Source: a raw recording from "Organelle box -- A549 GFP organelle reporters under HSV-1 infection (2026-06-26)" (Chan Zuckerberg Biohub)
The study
Live A549 human lung adenocarcinoma cells, each well carrying one GFP-tagged organelle marker, are left uninfected or given mCherry-tagged herpes simplex virus 1 (HSV-1) at MOI 3 and imaged on a spinning-disk confocal. For this marker there are 32 infected fields (wells B4, C4) and 9 uninfected fields (well A4).

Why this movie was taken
It is one infected field, well B4, of a systematic collection; nobody chose it for what it shows. Top left: GFP-tagged ACTB (actin cytoskeleton), a maximum projection that may not span the cells' whole depth. Top right: label-free phase, one plane. Bottom left: the virus's mCherry, which fills infected cells, one plane. Bottom right: Hoechst (DNA), one plane. Seven frames, at 0, 3, 6, 9, 12, 15 and 18 h after virus was added; 0.352 µm per pixel. Cells can move, divide or detach unseen between frames. Fluorescence is reduced in size and shown with gamma 0.7 at fixed contrast; the brightest parts can saturate. Bleaching, drift and focus are not corrected. Fields of one well may overlap and are not independent replicates.

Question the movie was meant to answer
Do the actin reporter, cell shape, nuclei and viral mCherry signal change over 18 h after virus is added, and if so when and in which cells?

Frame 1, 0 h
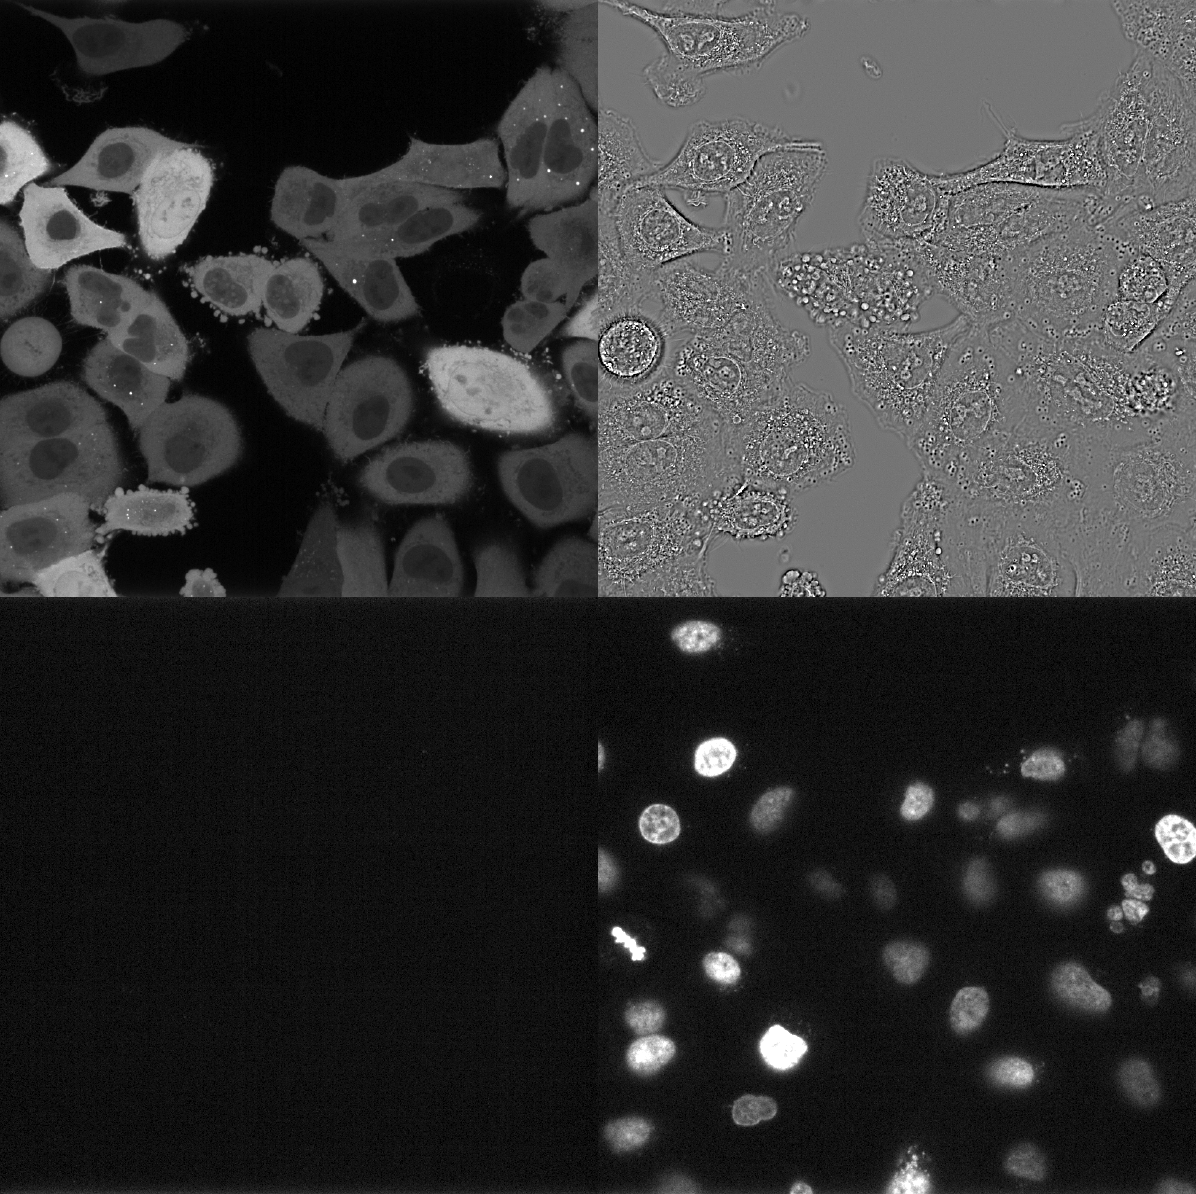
These A549 lung carcinoma cells carry GFP-tagged β-actin, which cycles between soluble monomers and the filaments that support the cortex, protrusions and adhesions. HSV-1 normally delivers its DNA to the nucleus, where viral genes are expressed in a cascade, the genome replicates and capsids assemble. In other cell systems, infection reorganises actin, marginalises host chromatin and rounds cells up. The experiment asks whether and when such changes follow the virus's mCherry, which reports viral gene expression rather than entry.

At 0 h no cell shows mCherry above background, as expected before a reporter could be made and mature; virus may already be binding, but that cannot be seen. Most cells are spread and attached to neighbours, with gaps in the layer. Their actin reporter is mostly diffuse in the cytoplasm and weaker in the nucleus, with few distinct fibres, so much of it is probably monomeric or in fine, unresolved meshwork. Expression differs widely between cells.

One rounded cell at the left is in metaphase, its DNA condensed into a plate, so the population is cycling. Several other cells already bleb, and a few nuclei are lobed or fragmented; one cell at the right holds several nuclei. Stress, recent division or incomplete attachment could each cause the blebbing. It precedes any detectable viral expression, so later blebbing or multinucleation alone cannot be attributed to HSV-1.

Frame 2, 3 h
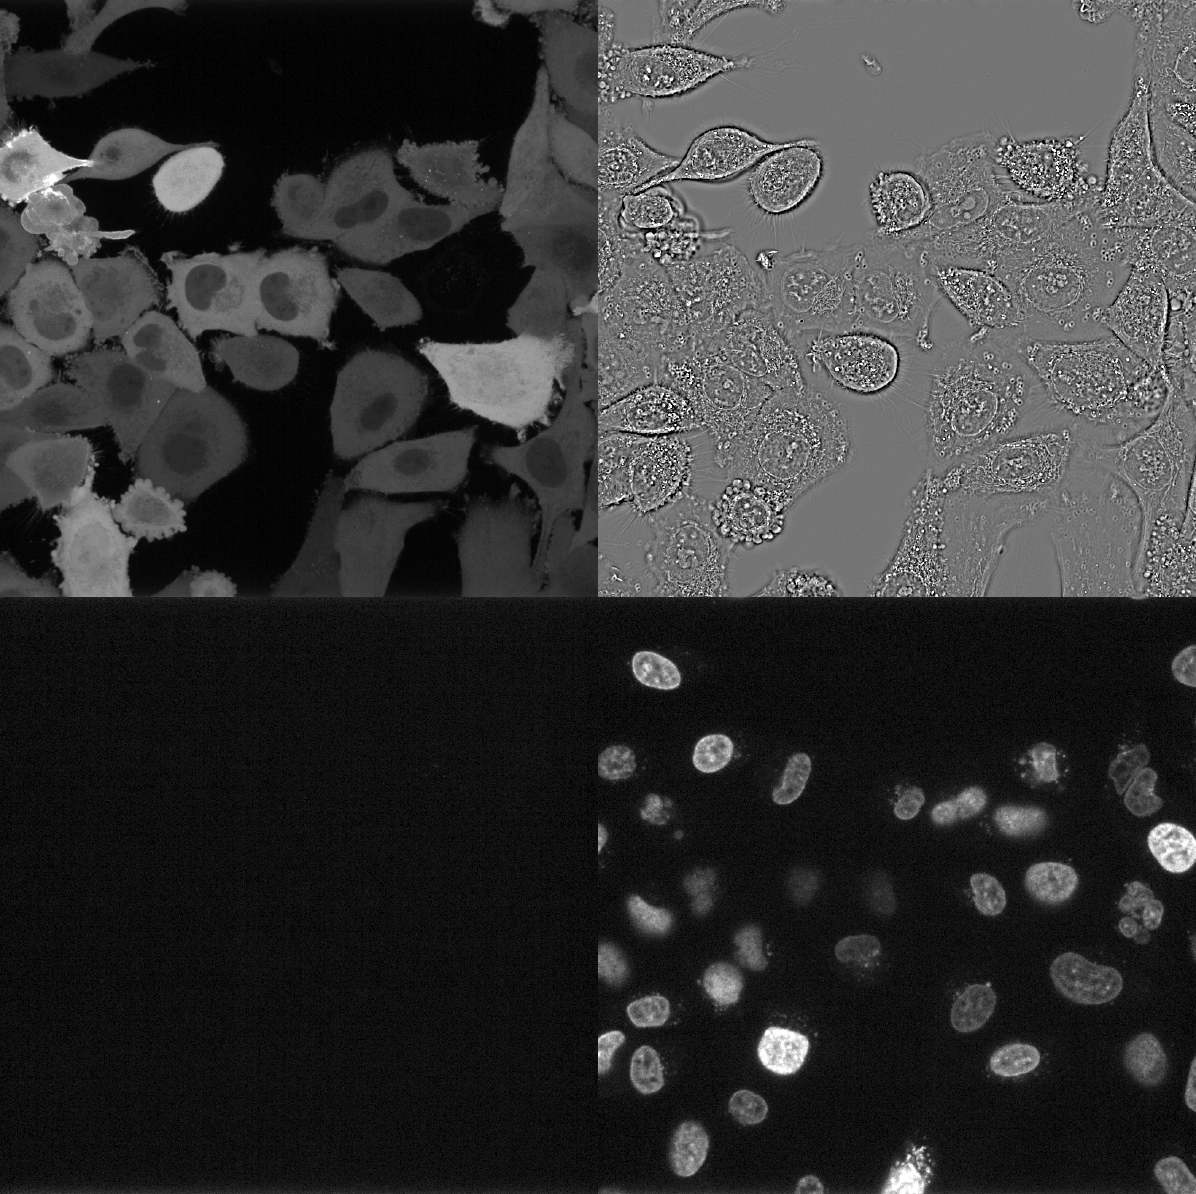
The actin cortex is remodelling strongly, but no cell yet shows mCherry above background, so the virus cannot be identified as the cause. Early viral genes may already be active below detection, but uninfected A549 cells also move and change shape.

The responses go in opposite directions, and the layer as a whole covers about as much area as before (58% against 56%). The blebbing central pair has apparently re-spread into smooth, flat cells with indented nuclei, so their blebbing was reversible; they could be recently divided daughters. Other cells have contracted: a strongly actin-expressing cell at upper left is now a compact oval fringed by fine processes, probably retraction fibres, and a formerly smooth cell at upper right now blebs. The spread, triangular cell at left seems to have collapsed into large lobes with fragmented DNA, suggesting apoptosis.

The metaphase figure is gone, and interphase nuclei lie nearby, consistent with completed division, though its daughters cannot be traced. Actin remains mostly diffuse, but nuclei stand out less darkly: their typical actin signal has risen from 0.58 to 0.77 of the surrounding cytoplasm, against 0.54–0.61 in three uninfected fields. Thickening cells, whose cytoplasm masks the nucleus in projection, could explain this.

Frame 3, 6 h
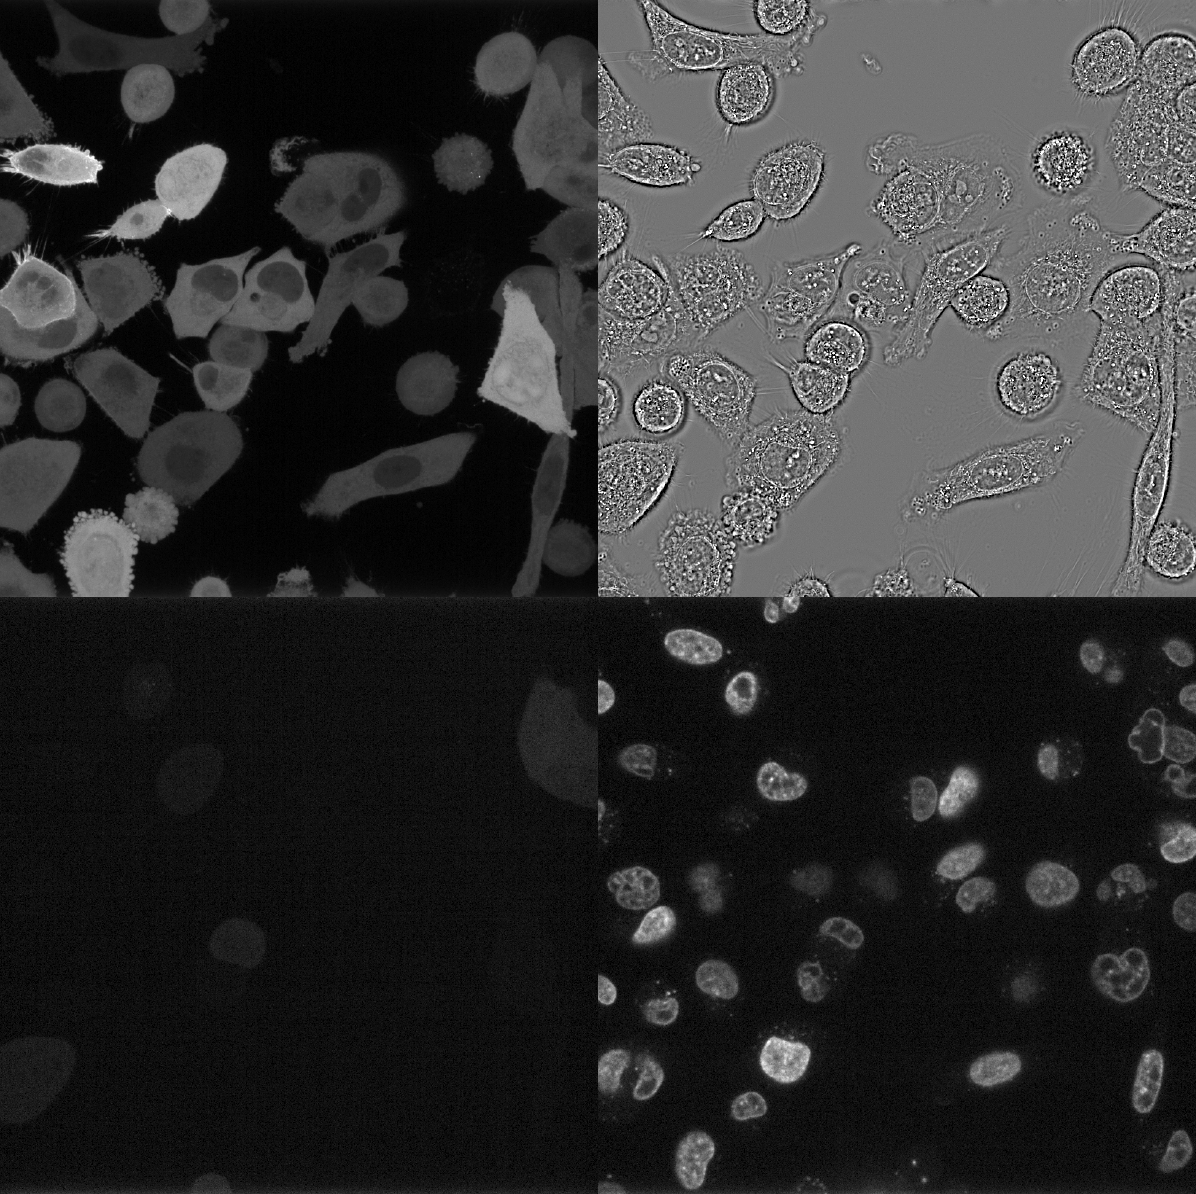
Viral gene expression has become detectable: six or seven cells now carry faint mCherry, probably the earliest-expressing members of an asynchronously infected layer. Several have DNA concentrated at the nuclear rim around a darker interior, clearest in the rounded cell at upper left. Viral replication compartments displacing host chromatin could produce this, but they are not labelled, and some mCherry-negative nuclei are also lobed and rimmed. About 28% of measurable nuclei are rimmed, against at most 9% in three uninfected fields.

Across the layer, many cells have lost spread area, becoming compact discs or spindles, some with thin processes that are probably retraction fibres; cell cover has fallen from 58% to 43%. Cortical contraction and weakened adhesion probably drive this. Uninfected fields instead filled in to 58–76%, so ordinary culture drift is unlikely. Yet several discs lack mCherry while large positive cells at lower left and upper right remain spread, so rounding does not track detectable reporter; infection below detection or a response to the inoculum is possible. Actin remains mostly diffuse in the positive cells.

The lobed cell at left cannot be followed with certainty. A small actin-bright spindle nearby shows only scattered DNA specks and may be its shrunken remains, which keeps apoptosis possible.

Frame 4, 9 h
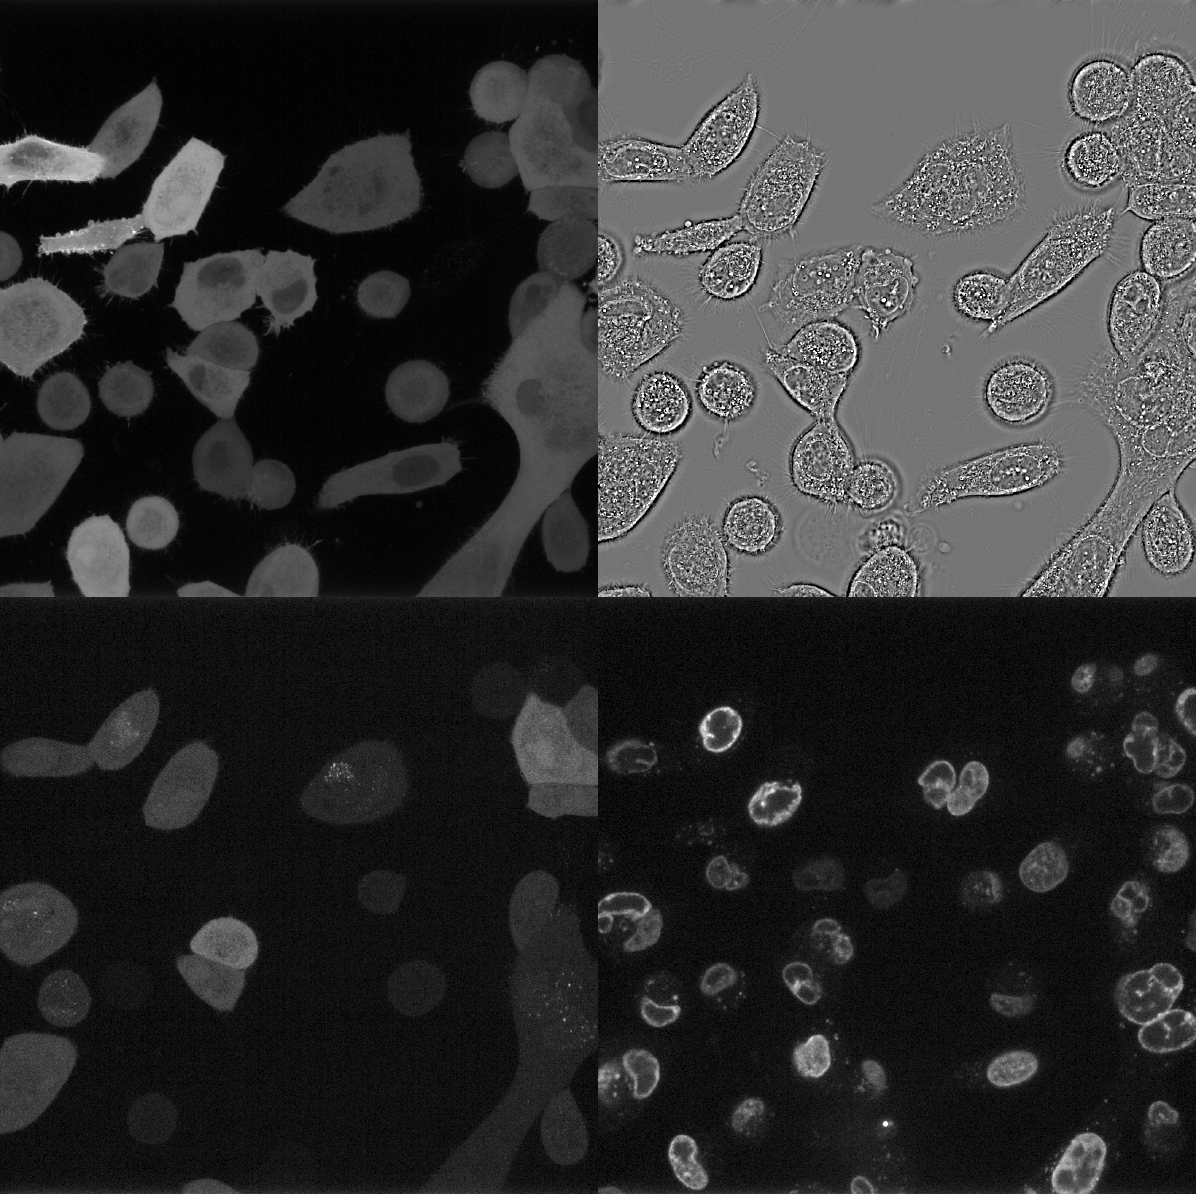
Viral gene expression is spreading and strengthening: well over a dozen cells now carry mCherry, strongest in the upper-right cluster and one of the central touching pair, while the flat central pair and the lower spindle remain negative. The actin-bright oval cell at upper left links reporter to nucleus most clearly: as its mCherry rises, its DNA moves from a textured mass to a bright rim around a dark interior. This strengthens the case for replication compartments displacing chromatin, although they remain unlabelled. In the upper-central binucleate cell, the upper-left spindle, the large left cell and the multinucleate cell, fine mCherry puncta lie mostly within the DNA outline, so many are probably nuclear viral assemblies.

At right, a very large cell with several nuclei now occupies the site of the actin-bright triangular cell and its dimmer neighbours. Its even actin signal is about 40% of the triangle's former level, while the territory of a dim spindle has brightened about twofold. That suggests fusion and cytoplasmic mixing, probably by viral glycoproteins, but flattening and migration could contribute, and multinucleate A549 cells also occur without virus.

Contraction is not one-way: several positive cells have elongated or spread, and blebbed margins at lower left have smoothed. Actin stays mostly diffuse, with nuclei in rounded cells hardly darker than cytoplasm.

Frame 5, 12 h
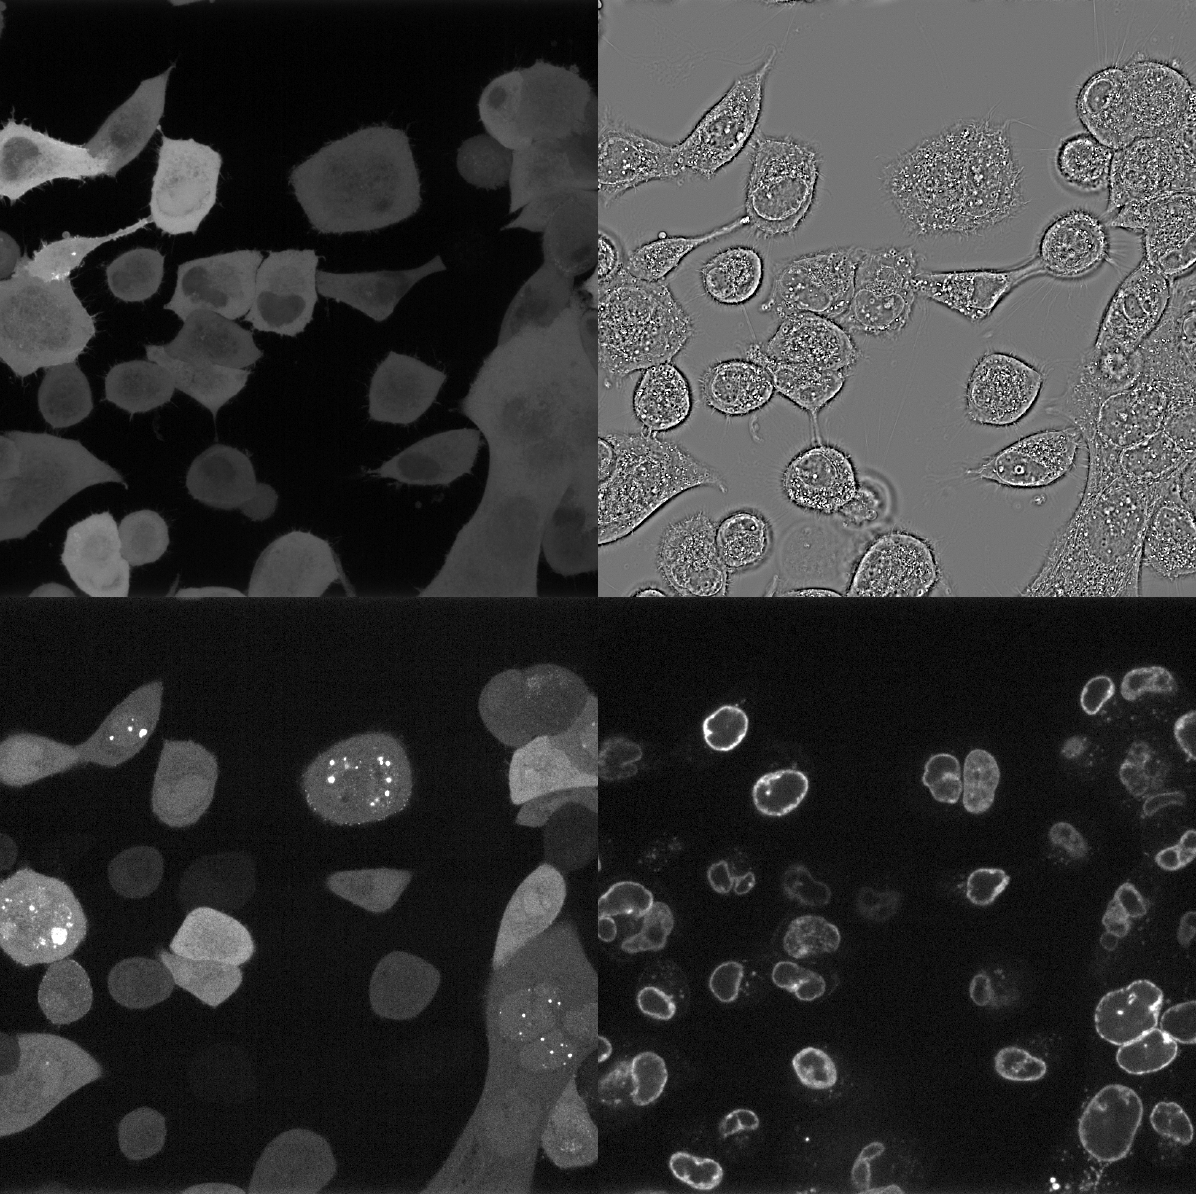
Late infection is now advancing across most of the layer: mCherry has risen in nearly every positive cell and become detectable in more, including one of the flat central pair and, only just, the lower spindle. Nuclei change alongside. About 85% of measurable nuclei now have smooth DNA rims around dark interiors, up from a third at 9 h, and those of the multinucleate cell at right appear larger, consistent with expanding replication compartments. In other cells, chromatin marginalisation accompanies compartment growth and nuclei enlarge by 12 h (PMC6832731). The multinucleate cell has also widened, while a neighbour with brighter mCherry keeps a sharp border, so the two have not visibly mixed contents.

In the binucleate upper-central cell, the upper-left spindle and the large left cell, fine mCherry puncta have given way to fewer, larger bodies, suggesting coalescence or growth. Most of the larger ones lie inside the DNA rims, pointing to viral protein assemblies within nuclei rather than lysosomes.

Shape remains uncoupled from reporter: a positive disc right of the central pair has apparently re-spread as a triangle, while its neighbour, at or barely above background in mCherry, has rounded. Actin stays largely diffuse, without new stress fibres.

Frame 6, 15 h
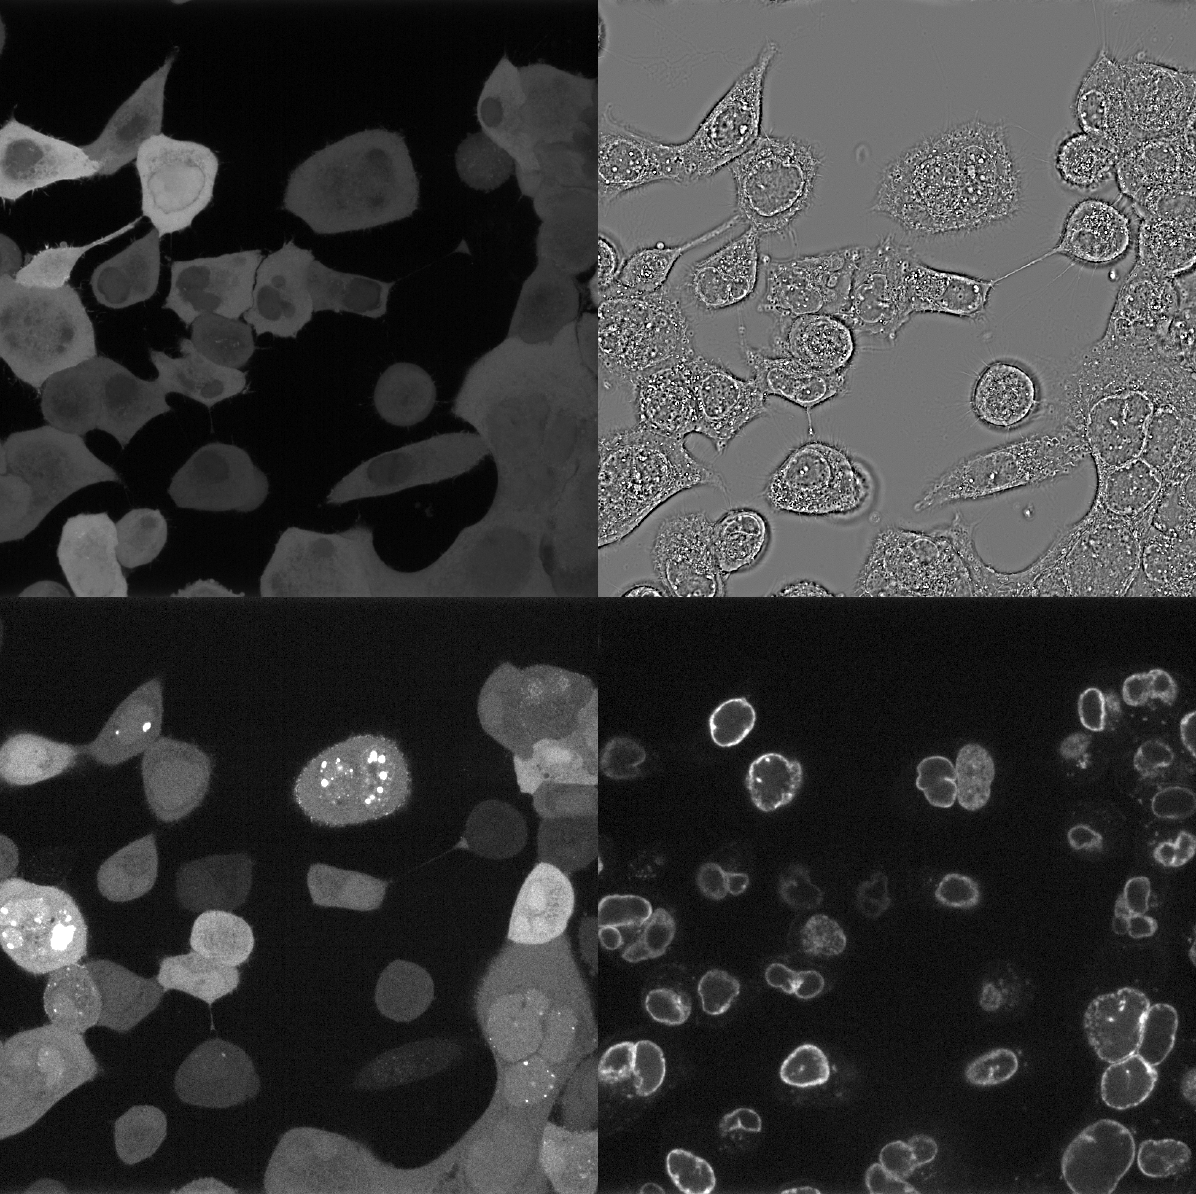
Viral gene expression is strengthening in the late responders: the lower spindle, barely detectable at 12 h, is now clearly though faintly positive, and the round cell right of the centre, at or barely above background at 12 h, now carries mCherry. Slow progression or cell-to-cell spread could explain the delay, so their earlier negativity did not show that they were uninfected. In other work even high-dose HSV-1 infection starts expressing over more than 3 h between cells (PMC5671993).

The multinucleate cell at right has spread towards the cell at the bottom and closed the gap between them. Where they meet, actin steps down by about a fifth while mCherry steps slightly up, so they probably abut or overlap rather than share cytoplasm. Its oval neighbour, much brighter in mCherry, also keeps a sharp border.

Viral product stands out more strongly in several nuclei, including those of that oval cell, the multinucleate cell and the large lower-left cell. In the binucleate and large left cells, mCherry bodies have grown brighter within the DNA rims, favouring nuclear viral assemblies.

Shape remains reversible. Several left-hand discs and the lower central cell have spread, and the triangular cell beside the central pair is now box-shaped against it, whereas a separate angular cell right of centre has rounded again. Actin lacks new stress fibres.

